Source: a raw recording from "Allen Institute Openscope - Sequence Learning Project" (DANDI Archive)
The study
Head-fixed mice on a running wheel passively watch three 2 s greyscale natural movie clips (A, B, C) during two-photon imaging of four visual cortical areas at two depths each. Random-order sessions come before and after training on fixed A-B-C; the study asks whether neurons come to predict the sequence.

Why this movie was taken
One of many recordings, not chosen for its content; a random-order session with 3 earlier training sessions on record. Awake male mouse 680787 (110 days, Cux2-CreERT2;Camk2a-tTA;Ai93), anteromedial visual cortex (AM), 259 um deep, 49 min into the session. GCaMP6f in upper-layer excitatory neurons brightens when a cell fires. Left: fluorescence, fixed contrast. Right: dF/F against each pixel's median in this clip, black 0% to white +25%; flickering speckle is noise. 142 frames, 0 to 59.26 s, about 0.42 s apart (4 raw frames averaged), 1.21 um per pixel, smoothed, motion-corrected by the authors. Onsets (s): A 10.8, 18.8, 24.8, 28.8, 30.8; B -1.2, 0.8, 14.8, 20.8, 32.8, 36.8, 42.9, 46.9; C 4.8, 12.8, 26.8, 34.8, 44.9, 56.9; grey 2.8, 6.8, 8.8, 16.8, 22.8, 38.8, 40.8, 48.9, 50.9, 52.9, 54.9, 58.9. Running: 0 cm/s except a mean of 1 at 33-36 s.

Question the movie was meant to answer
Which cells, if any, change brightness, when, and is there any relation to clips, grey screen or running?

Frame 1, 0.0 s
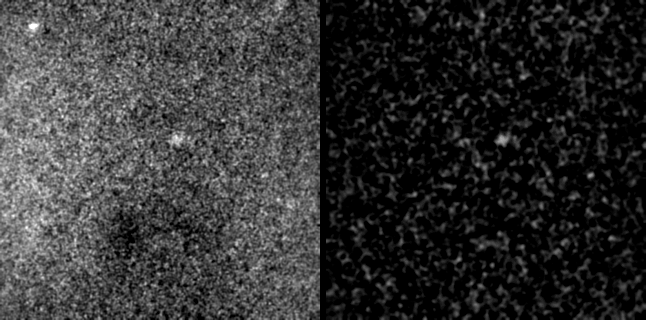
This is a sheet of upper-layer excitatory neurons in AM, a higher visual area, in an awake mouse. These pyramidal cells integrate input from V1, other visual areas and thalamus with local recurrent and inhibitory signals. When one spikes, voltage-gated channels admit calcium, which binds GCaMP6f and brightens the soma. The dye rises within tens to hundreds of milliseconds but decays over several hundred, so brightness reports recent spiking, and single spikes may go undetected. In other studies, upper-layer firing is sparse, and locomotion and arousal alter its gain. Clips A, B and C arrive here in random order among grey periods, after three training sessions, so activity could reflect the image, a violated expectation or internal state.

At this moment the mouse is still and clip B has been on for 1.2 s. The population is mostly quiet: one soma-sized patch near the centre of the field stands above its own median in dF/F and is also visible in raw fluorescence, so one neuron has probably fired recently. A single frame cannot tie it to clip B. The brightest raw spot, in a corner, has no matching dF/F rise, so it is near its usual level, perhaps a cell with high resting fluorescence. The dim region is probably shadowed by an overlying vessel.

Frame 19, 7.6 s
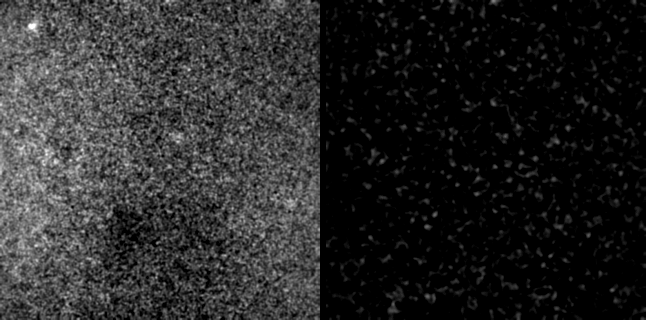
Two neurons fire separately and more than once here, which fits sparse, brief spiking rather than a population response. The central neuron stays raised at 0.4 s, sinks by 1.3 s while clip B is still on, rises weakly again at 1.7 s and is gone by 3.4 s. That decay and return fit GCaMP6f calcium clearance followed by a second, smaller burst.

A second neuron, near the edge farthest from the bright corner cell, fires most strongly at 1.7 s, 0.9 s into B, and fades through 2.1 s. The same soma rises again at 4.6 and 5.0 s and falls by 5.5 s. That second rise is already at full size at about the moment clip C begins (4.8 s), too early for C to explain comfortably, so spontaneous firing or anticipation is more likely; one occurrence cannot separate them. B could have driven both cells at 1.7 s, but shared spontaneous input could too.

The mouse is still, so running cannot explain any of these changes. The rises are confined to soma-sized patches, so a sheet-wide depth shift is a poor explanation. The sheet now looks quiet under grey, with its diffuse signal near the lowest so far.

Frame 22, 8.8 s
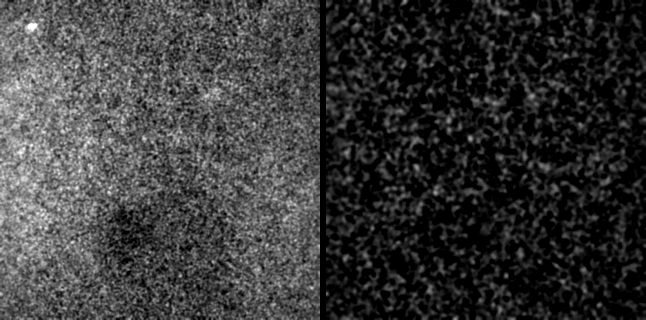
The tissue as a whole brightens slightly under grey, instead of one neuron firing strongly. From 8.0 s, and more clearly by 8.4 and 8.8 s, weak positive dF/F spreads across nearly the whole field, and the raw background lifts modestly. Since the rise falls between somata as well, it probably comes from neuropil, the mesh of labelled dendrites and axons, where many small calcium signals sum during shared input. The mouse is still and the screen has been grey since 6.8 s, so neither running nor a clip onset explains it. Spontaneous network activity or a shift in arousal could; so could slight axial movement or a change in blood volume, which alters light absorption.

Above the centre, a faint soma-sized patch stands out in raw fluorescence at 8.4 and 8.8 s, with weak dF/F support. It may be a neuron firing a few spikes or refocused by tissue movement. The central patch has faded again, still without a convincing transient.

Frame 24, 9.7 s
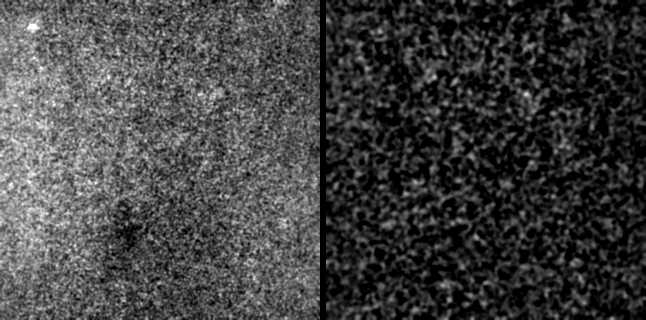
The shared signal keeps climbing under grey, and the patch above the centre is a possible but unproven firing cell. Diffuse fluorescence reaches about 3% above its median at 9.7 s, rising over some four frames in all parts of the field together. That gradual, coherent climb fits neuropil calcium during shared input, with the mouse still and no clip on screen.

The patch above the centre strengthens in raw fluorescence and dF/F at 9.2 s, then weakens but persists at 9.7 s. A few spikes followed by GCaMP6f decay would fit. However, it is broad, split into parallel streaks, and barely exceeds the raised signal around it, so dendrites, neighbouring cells or a brief tissue shift could also produce it. Spontaneous recurrent activity is the simplest neural explanation; anticipation cannot be tested from one event.

The dark area looks smaller at 9.7 s, but it lifts roughly with the tissue around it, so its shape gives little evidence for a depth shift. Slow drift or a change in blood volume remains possible. A much smaller spot at 9.2 s lasts one frame, too little to call a neuron's response.

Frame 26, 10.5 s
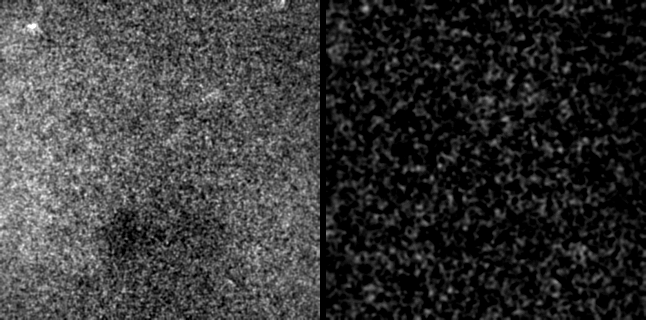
The sheet is settling back towards baseline, with no new neuron clearly firing. Diffuse dF/F between somata weakens at 10.1 s and is sparser still by 10.5 s, but it remains about 1% above its median, so the rise that began under grey has not fully ended. Its stepwise fall over two frames fits neuropil calcium clearing after a spell of shared input, since GCaMP6f clears in under a second. The dark region looks larger again by 10.5 s, but its brightness relative to the tissue around it hardly changes, so fading of the shared signal explains this without any depth shift. A blood-volume change or slow drift remains possible.

The neuron above the centre loses its distinct dF/F peak by 10.1 s but keeps a faint raw patch, which fits some resting fluorescence. The patch at the field's edge shows no convincing dF/F rise. Clip A starts at 10.8 s, so its immediate baseline is a sheet still partly raised and falling; a drop after A's onset would not by itself mean suppression.

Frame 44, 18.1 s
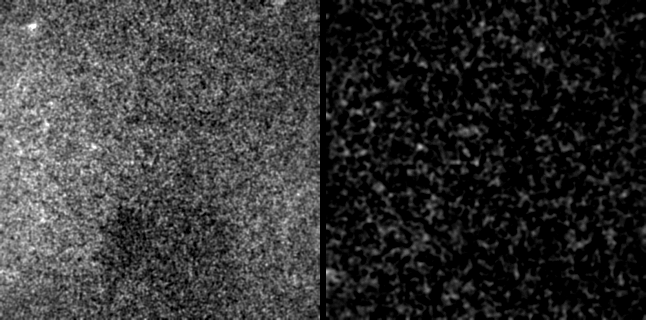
The sheet passes through two more shared rises, and the cell above the centre may fire once. Diffuse signal is high again at 10.9 s, already rising as clip A begins, and falls through A to a low at 12.2 s. It then jumps at 13.0 s, 0.2 s into C, and stays raised until 13.9 s. C could recruit neuropil this quickly, but the earlier glow came under grey, so spontaneous input fits as well; blood volume and slow movement also remain possible.

The patch above the centre stands out in raw fluorescence and dF/F at 14.3 s and is gone in the next frame. Clip C has been on for 1.5 s and B starts only at 14.8 s, so B cannot drive it. A few spikes could do this, but the patch is elongated and broader than one soma, so dendrites, neighbouring cells or a tissue shift may contribute. The earlier candidate rise there came under grey, so it is not tied to C alone.

The edge neuron that rose around the previous C onset stays quiet after this one, weakening any reliable fast C response. The bright corner cell gains only modest dF/F with the diffuse rise. B brings no population rise, and the mouse stays still. A faint patch in the corner below the bright corner cell at 17.2-18.1 s, under grey, is only a candidate for firing.

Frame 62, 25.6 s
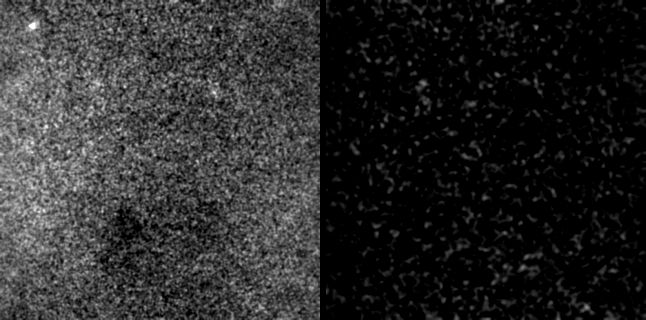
One neuron beside the dark region, toward the bright corner cell, fires two clear bursts, the best-isolated somatic events since those near the start. Its compact soma rises sharply at 18.5 s, under grey and before clip A begins at 18.8 s, stays high at 18.9 s and is gone by 19.8 s. That course fits a short burst with GCaMP6f clearance. The cell rises again from 21.4 s, 0.6 s into B, peaks at 22.3 s, is still high at 22.7 s and fades by 23.5 s, into grey. This longer, weaker rise fits several spikes spread over a second. Since the surrounding signal is near a low at 22.7 s, the shared glow cannot explain it.

The first burst came under grey, so the cell does not need a clip; B could have added to the second, but the mouse is still and one repeat cannot show a preference. Anticipation of A cannot be tested from one event.

Diffuse signal rises and falls several times, high near 18.5, 21.4 and 23.5 s, low near 19.3, 22.7 and 25.2 s. Shared neuropil calcium could produce this, with movement or blood volume as rivals. Two lows fall 0.4-0.5 s into A, but another comes late in B, so suppression by A is not established. The bright corner cell shows no matching rise.

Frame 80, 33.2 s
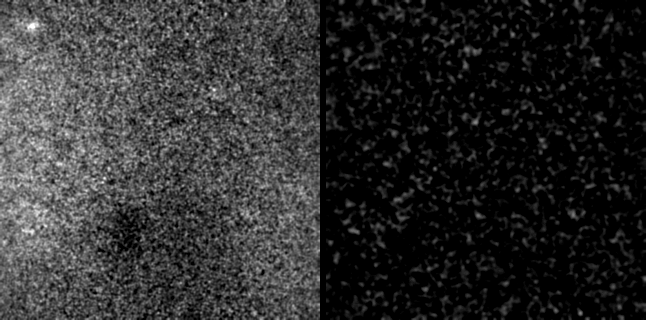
One neuron near the edge on the corner cell's side probably fires a short burst: a compact, soma-sized peak stands out in raw fluorescence and dF/F at 28.2 s, is less than half as high at 28.6 s and is gone by 29.4 s. It comes 1.4 s into C and before A, so A cannot drive it; C or spontaneous input could. The fading tail fits GCaMP6f clearance, but a thin streak brightens along the same scan lines and the corner cell is smeared at 28.2 s, so a momentary tissue shift is a real rival.

The sheet is at its lowest at 26.5 s, late in A, then rises abruptly at 26.9 s and is higher by 27.7 s, within C. It also rises to a peak at 29.4 s, 0.6 s into the next A, and is weaker by 29.8 s. Shared neuropil input fits, as do movement or blood volume. The rise after A argues against a general suppression by that clip, and the repeated A brings only a modest signal. The jump after C resembles that at 13.0 s, but C at 4.8 s brought none, so a C response is unproven.

At 33.2 s, 0.4 s into B and within the 3 s block that contains slow running, the sheet is quiet, with no visible locomotion effect yet.

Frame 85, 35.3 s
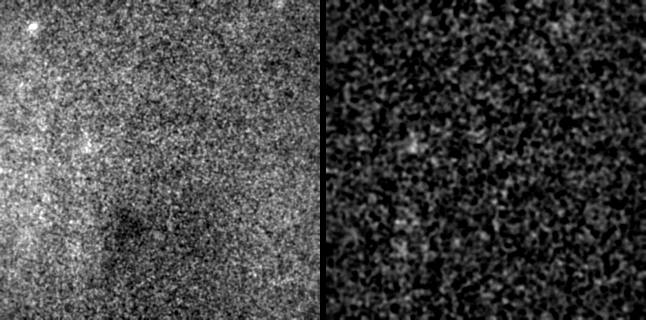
The sheet stays near baseline through most of clip B, then brightens abruptly at 35.3 s, 0.5 s into C and within the 3 s block that contains slow running. Diffuse dF/F varies only weakly until 34.9 s, then rises across somata and the spaces between them, to about 3% above the median, which fits many dendrites and axons sharing input. Against this glow, one roughly soma-sized patch on the corner cell's side stands out in both raw fluorescence and dF/F, so a neuron there has probably just fired a few spikes. A second, broader patch closer to the lower edge is also raised.

C could drive the glow, and so could a change in arousal. Running is a less simple explanation in this area: in other recordings it tends to raise V1 activity, whereas AM neurons on average fall slightly with running during stimuli, with many cells of either sign [PMC8967903]. Similar, smaller glows came under grey with the mouse still, so neither a clip nor running is required. Running can also shift the brain, but the dark region keeps nearly its usual contrast with its surroundings, so movement is possible rather than shown. Whether the soma's signal decays like GCaMP6f or follows the glow should help separate these.

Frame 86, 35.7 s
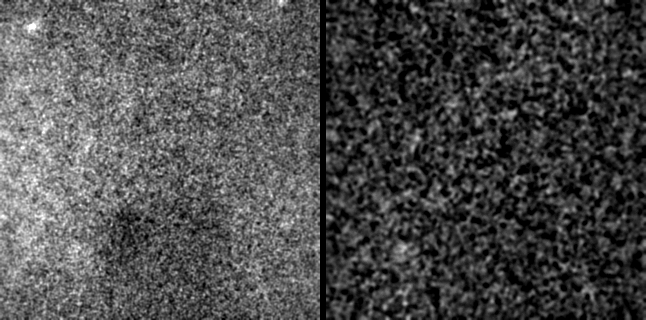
The soma signal and the diffuse glow now part ways. The neuron on the corner cell's side loses more than half of its compact rise within one 0.4 s step, leaving a thin, weaker remnant, while the glow between somata grows to its highest in the clip so far, about 4% above the median. The patch therefore did not simply follow the glow. A few spikes followed by calcium clearance would fit: in other mice GCaMP6f fluorescence halved in roughly 0.14-0.35 s after visual responses [PMC4177405], so this loss needs no special explanation, though noise may have sharpened the earlier peak.

The growing glow, 0.9 s into C and still within the block containing slow running, fits sustained neuropil input driven by the clip, arousal or both. It rises in all parts of the field, and the dark region keeps its contrast with the tissue around it, so a depth shift is possible but has no clear support here.

A second soma-sized patch, on the same side but closer to the lower edge, stays equally raised in both frames, making it another firing candidate, although its rise has so far matched the glow.

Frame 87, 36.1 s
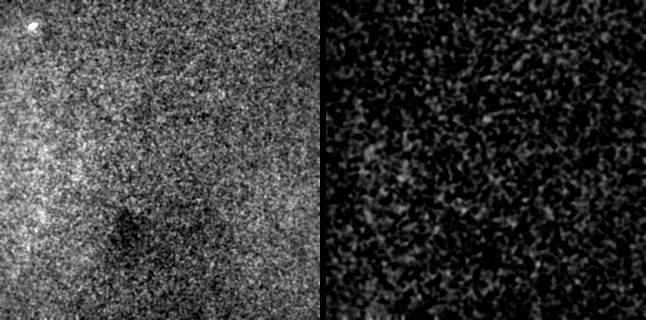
The sheet-wide glow falls by about two thirds within one 0.4 s step, while clip C is still on and near the end of the block with slow running. It is not gone: a weaker diffuse signal, about 1.6% above the median, remains. A loss of this size is compatible with GCaMP6f clearing once shared input stops, given half-decays of roughly 0.14-0.35 s in other mice [PMC4177405], so falling neuropil calcium is a sufficient explanation. The dark region looks somewhat deeper, and a return of the brain to an earlier depth after running could add to the fall. However, the corner cell stays within its usual range, so opposite changes in two structures, which would favour movement, are not established. The glow therefore remains compatible with a response to C, with arousal, or with spontaneous input, and one event cannot choose among them.

The soma-sized patch closer to the lower edge vanishes with the glow. It could be a neuron sharing the population's input or a structure that came into focus, so it is weak evidence for independent firing. Nearer the dark region, on the same side, another broad patch is newly raised, a possible start of firing.

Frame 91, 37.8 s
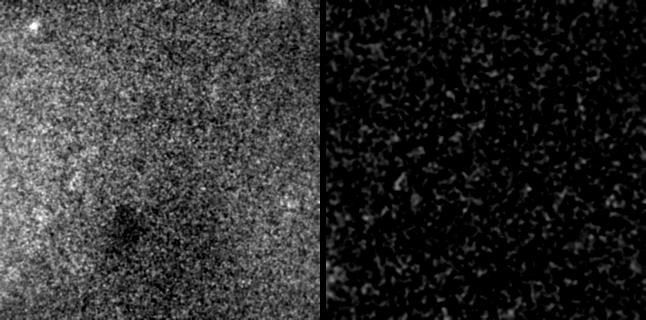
One neuron between the dark region and the corner cell's side of the sheet probably fires a brief burst: its patch, already faintly raised at 36.1 s, becomes a soma-sized, slightly elongated peak in both raw fluorescence and dF/F at 36.6 s while the sheet around it is dimming. The dark region hardly changes between these frames, so this is better isolated from a sheet-wide depth shift than the patches at 35.3 s. It comes 1.8 s into C and 0.2 s before B, near the end of the slow running. B therefore cannot drive it; late C input, lingering arousal, anticipation or spontaneous firing could.

The peak is mostly lost by 37.0 s, quick even for GCaMP6f, so a local tissue shift remains possible. A faint trace in nearly the same place at 37.4 and 37.8 s may be remaining calcium or the soma's cytoplasm around its unlabelled nucleus.

B evokes no clear population rise: diffuse dF/F keeps drifting down to its lowest of this interval 1.0 s after onset. The edge neuron on the far side, which fired near the start of the recording, is weakly raised from 37.4 s, too little to call a burst.

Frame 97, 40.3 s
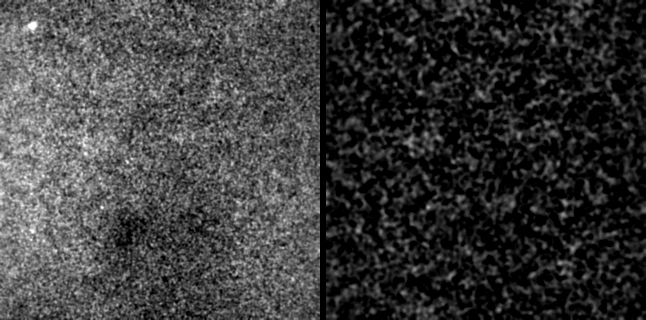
A neuron near the lower corner on the bright corner cell's side probably fires a short burst late in clip B. Its soma-sized patch is only a trace at 37.8 s, peaks in both raw fluorescence and dF/F at 38.2 s, 1.4 s into B, shrinks by 38.7 s and is gone by 39.1 s. This gradual loss fits GCaMP6f decay better than the one-frame peaks before it, and the patch outlasts a drop in the surrounding signal, so a sheet-wide depth shift explains it poorly. It starts before grey at 38.8 s; B or spontaneous input could drive it. A faint patch in about the same place just before 18.1 s, under grey, suggests the cell does not need B. The curved patch seen at 37.8 s does not persist, so it is weak evidence for a soma.

Diffuse dF/F then climbs stepwise from 39.1 to 40.3 s, with the mouse still. Shared neuropil input after clip offset or spontaneous activity could do this. Neither the corner cell nor the contrast of the dark region changes with the climb, which gives no support to a depth shift; slow drift and blood volume remain possible.

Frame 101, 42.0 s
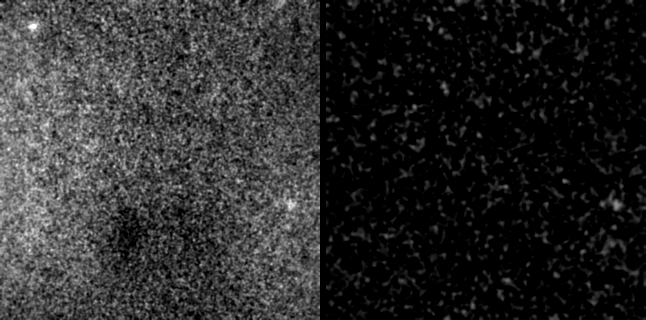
The edge neuron far from the bright corner cell probably fires again under grey while the surrounding signal falls. Its soma-sized patch is faint in raw fluorescence at 41.2 s, clear in raw and dF/F at 41.6 s, and still compact at 42.0 s. It lies in the same place as the soma that rose during B at 1.7 s and again near the first C onset, so this is one recurrently active cell. Persistence across frames and growth against a falling background fit a few spikes with GCaMP6f calcium lingering, better than the one-frame peaks did, though this rise is smaller than the one at 1.7 s.

The screen has been grey since 38.8 s, B starts only at 42.9 s and the mouse is still, so spontaneous activity is the simplest cause; anticipation cannot be tested from one event. Firing under B earlier and under grey now argues against a strict preference for one clip.

The diffuse glow holds until 40.8 s, then fades stepwise to a low at 42.0 s. This fits declining neuropil calcium, though depth drift or blood volume remain possible, and drift could also refocus the soma.

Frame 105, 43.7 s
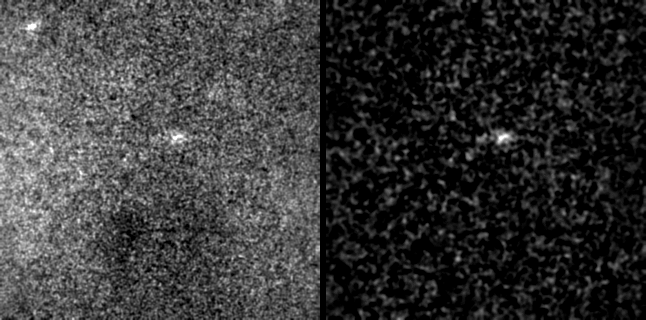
The central neuron probably fires a burst early in clip B. A faint patch beside or overlapping its position at 43.3 s, 0.4 s into B, becomes a compact peak in both raw fluorescence and dF/F at 43.7 s, far brighter than its surroundings. Its position matches, within about a soma's radius, the central patch seen 1.2 s into B at the start, so this is very probably the same cell. The mouse is still, so running does not explain it. A visual response to B is possible, but the cell stayed quiet through the B clips at 14.8, 20.8, 32.8 and 36.8 s, so any B response is unreliable. The patch is stretched along the scan lines, so tissue movement may shape it.

The edge neuron that fired under grey loses its compact peak at 42.4 s, spreads into a weaker, streaked patch and is gone by 43.3 s, which fits calcium clearance with some movement.

Diffuse dF/F climbs stepwise from 42.9 s. Neuropil input driven by B could do this, but B at 36.8 s was followed by a low, so spontaneous drive or depth drift remain as likely.

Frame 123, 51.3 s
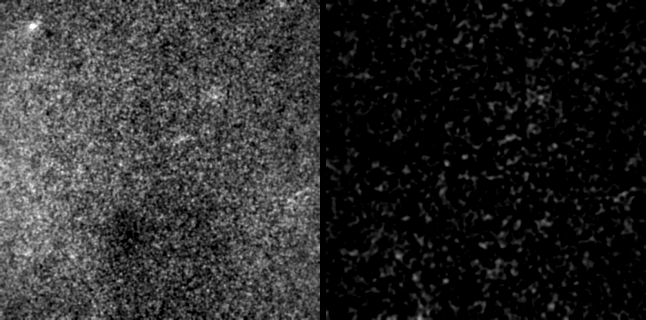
The central neuron stays active for about seven seconds across three stimuli, joined once by a brighter neighbour. It peaks at 44.1 s in B, keeps more than half its rise at 45.0-45.4 s, rises again to its maximum at 46.2 s, 1.3 s into C, then declines through the next B to a trace at 48.8 s. It rises once more at 49.2 s, as grey returns, and holds until 50.4 s. A rise lasting much longer than GCaMP6f decay means repeated spiking.

The neighbour starts at 45.8 s and gives the strongest transient so far at 46.2 s; its tapering extension may be a proximal dendrite. It falls stepwise to a weak signal by 47.9 s. The surrounding signal stays low at the peak, so no glow explains the pair. Shared input from C could drive both, but no such pair followed earlier Cs, and the central cell was already active in B and fires again under grey. The mouse is still.

A neuron near the edge on the corner cell's side also fires at 44.6 s, just before C, and fades slowly until 47.1 s. The opposite edge neuron fires at 50.0-50.9 s under grey. At 50.4 s both it and the central cell stay bright while the diffuse signal has fallen, so firing fits better than refocusing. By 51.3 s the sheet is quiet.

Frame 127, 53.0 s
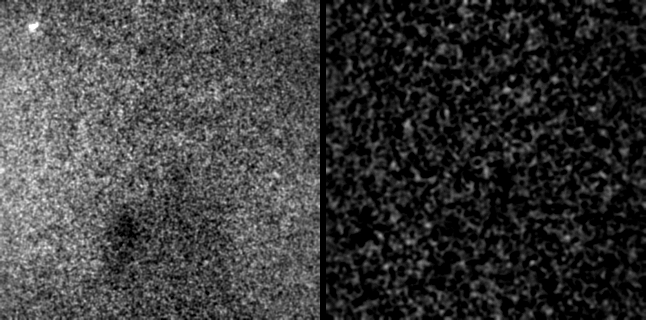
The sheet drifts from its low point into another diffuse glow, with no neuron clearly firing a burst. dF/F between somata is slightly higher at 51.7 s, changes little at 52.1 s, then rises across the field at 52.5 and 53.0 s. The screen has been grey since 48.9 s and the mouse is still, so clip onsets and running are not needed. This resembles the slow climb under grey from 39.1 s: spontaneous shared neuropil input would fit, probably with changing arousal, but pupil data would be needed to test that. The corner cell's own signal does not change with the glow and the core of the dark region stays in place, so a large depth shift is not obvious; slow drift or blood volume remains possible.

One broad patch toward the top edge, roughly where the brighter neuron fired at 46.2 s, strengthens weakly in both signals at 51.7 s and largely fades by 52.1 s. A few spikes could do this, but it barely exceeds the noise. The central cell's faint raw remnant at 51.3 s is lost by 53.0 s.

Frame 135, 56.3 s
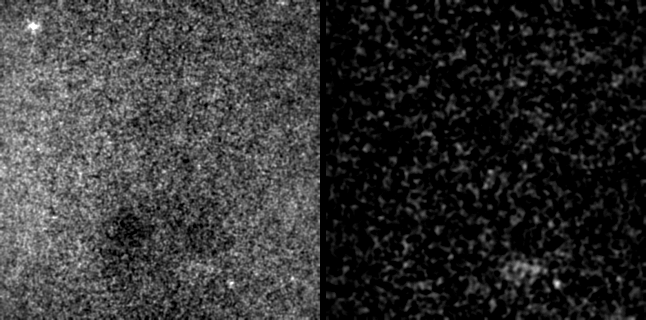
The glow fades under continuous grey, and firing becomes local. Diffuse dF/F drops between 53.0 and 53.4 s and then fluctuates weakly, which fits falling shared neuropil calcium, though small depth changes remain possible.

A neuron beside the dark region, on the same side as the bright corner cell, probably fires a few spikes. Its broad patch is faint at 54.2 s, brightest in raw fluorescence and dF/F at 54.6 s, weak at 55.1 s and gone by 55.9 s, a course that fits GCaMP6f clearance.

At 56.3 s two neighbouring structures near the bottom edge rise against a dim background: a compact spot and a patch broader than one soma, perhaps dendrites or several cells. Joint local firing is plausible, but the corner cell is streaked and the dark region looks split, so movement or refocusing is a real rival. C starts only at 56.9 s and the mouse is still, so neither drives this; spontaneous activity is simplest, and anticipation cannot be tested from one event.

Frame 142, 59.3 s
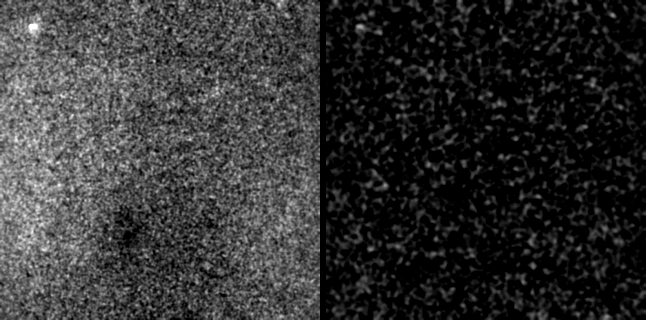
The bright corner cell now shows its first convincing transient. Its dF/F rises clearly by 58.0 s, peaks at 58.4 s, falls by 58.8 s and leaves a trace at 59.3 s, which fits a burst with GCaMP6f clearance. The surrounding signal is near its lowest at the peak, so a glow cannot explain it; a depth shift could contribute, since the dark region broadens. C began at 56.9 s and could drive the cell, but earlier C clips gave no clear match.

A neuron at the edge on the corner cell's side begins rising at 56.7 s, before C, peaks at 57.2 s and fades by 58.4 s. C therefore did not start this transient, though it could have strengthened it. Near the bottom edge, the broad patch persists to 57.2 s while its compact neighbour is lost at once, making calcium more credible for the former.

The clip thus ends with sparse, separate firing and no reliable tie to image, grey or running.

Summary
Upper-layer AM neurons combine visual, recurrent and inhibitory input. When one spikes, calcium entry brightens GCaMP6f, which then fades within about a second. Over this minute most of the sheet stayed quiet while a few neurons fired separately, some repeatedly. A central neuron rose at 0.0-0.4 and 1.7 s, then stayed active on and off from 43.7 to about 50.9 s, joined from 45.8 s by a brighter neighbour that peaked at 46.2 s. A neuron near one edge rose at 1.7, 4.6-5.0, 41.6-42.0 and 50.0-50.9 s. A neuron beside the dark region fired at 18.5-18.9 s and again at 21.4-23.1 s. Others rose at 38.2, 44.6 and 57.2 s, and the bright corner cell at 58.0-58.8 s. Brief peaks at 14.3, 28.2, 35.3 and 36.6 s are less secure, because tissue movement could mimic them. Diffuse signal also rose and fell by a few per cent across the sheet (highest near 9-11, 13, 18.5, 21-23.5, 35.7, 40, 49.6, 53 and 57 s). Shared neuropil calcium could cause this; movement or blood volume could too.

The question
Partly. Several cells clearly change brightness, best shown at 18.5, 44.1, 46.2 and 58.4 s. The central cell was raised in B at 0.0-1.7 and 43.7 s, but stayed quiet in four other B clips and also fired during C and grey. The edge cell rose in B, in grey, and at about the moment a C began, too early for C to drive it comfortably. The cell beside the dark region fired first under grey, before A, then during B. The neighbour's transient at 46.2 s and the corner cell's at 58.4 s fell within C without matching responses to earlier Cs. Diffuse signal jumped after C at 12.8, 26.8 and 34.8 s but not at 4.8, 44.9 or 56.9 s. Shuffling the stimulus labels gave no reliable difference for the diffuse signal or for the four recurrent or strongest cells tested. The only slow run, timed to a 3 s block, overlapped the largest glow at 35.3-35.7 s; one event cannot assign it to running, to C or to chance. No reliable tie to clips, grey or running emerged; with so few repeats this cannot exclude one or test sequence prediction.

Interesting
1. Activity is concentrated in a few neurons that return under different stimuli: the central cell under B, C and grey, the edge cell under B and grey, the cell beside the dark region under grey and B. They may be readily excited by shared local input, with responses that vary with internal state. I am fairly sure they recur and unsure why. Averaging their traces over all trials, with pupil size as a covariate and shuffled onsets as a control, would test this.

2. Glows appear without running, here and in the same field a week earlier with the mouse still. They rise together across the field, and neither the corner cell nor the edge patch follows them, which gives a depth shift little support. The fall at 36.1 s, by about two thirds in 0.4 s, is within reach of GCaMP6f clearance [PMC4177405]. Blood volume is a real rival, since activity-independent GFP in cortex shows changes of about 1% at running onset [PMC12119086]. I am sure they occur and unsure of their source. Pupil data, a depth estimate from a z-stack and a calcium-insensitive second fluorophore would separate these.

3. The corner cell stays bright but shows one convincing transient, at 58.4 s. A bright soma in the corresponding place also had a transient in the recording a week earlier, so it is probably a healthy, occasionally active cell. It may express much indicator, hold high resting calcium or fire tonically; I have low confidence in choosing among these. High-resolution imaging for a GCaMP-filled nucleus and targeted electrical recording would help.

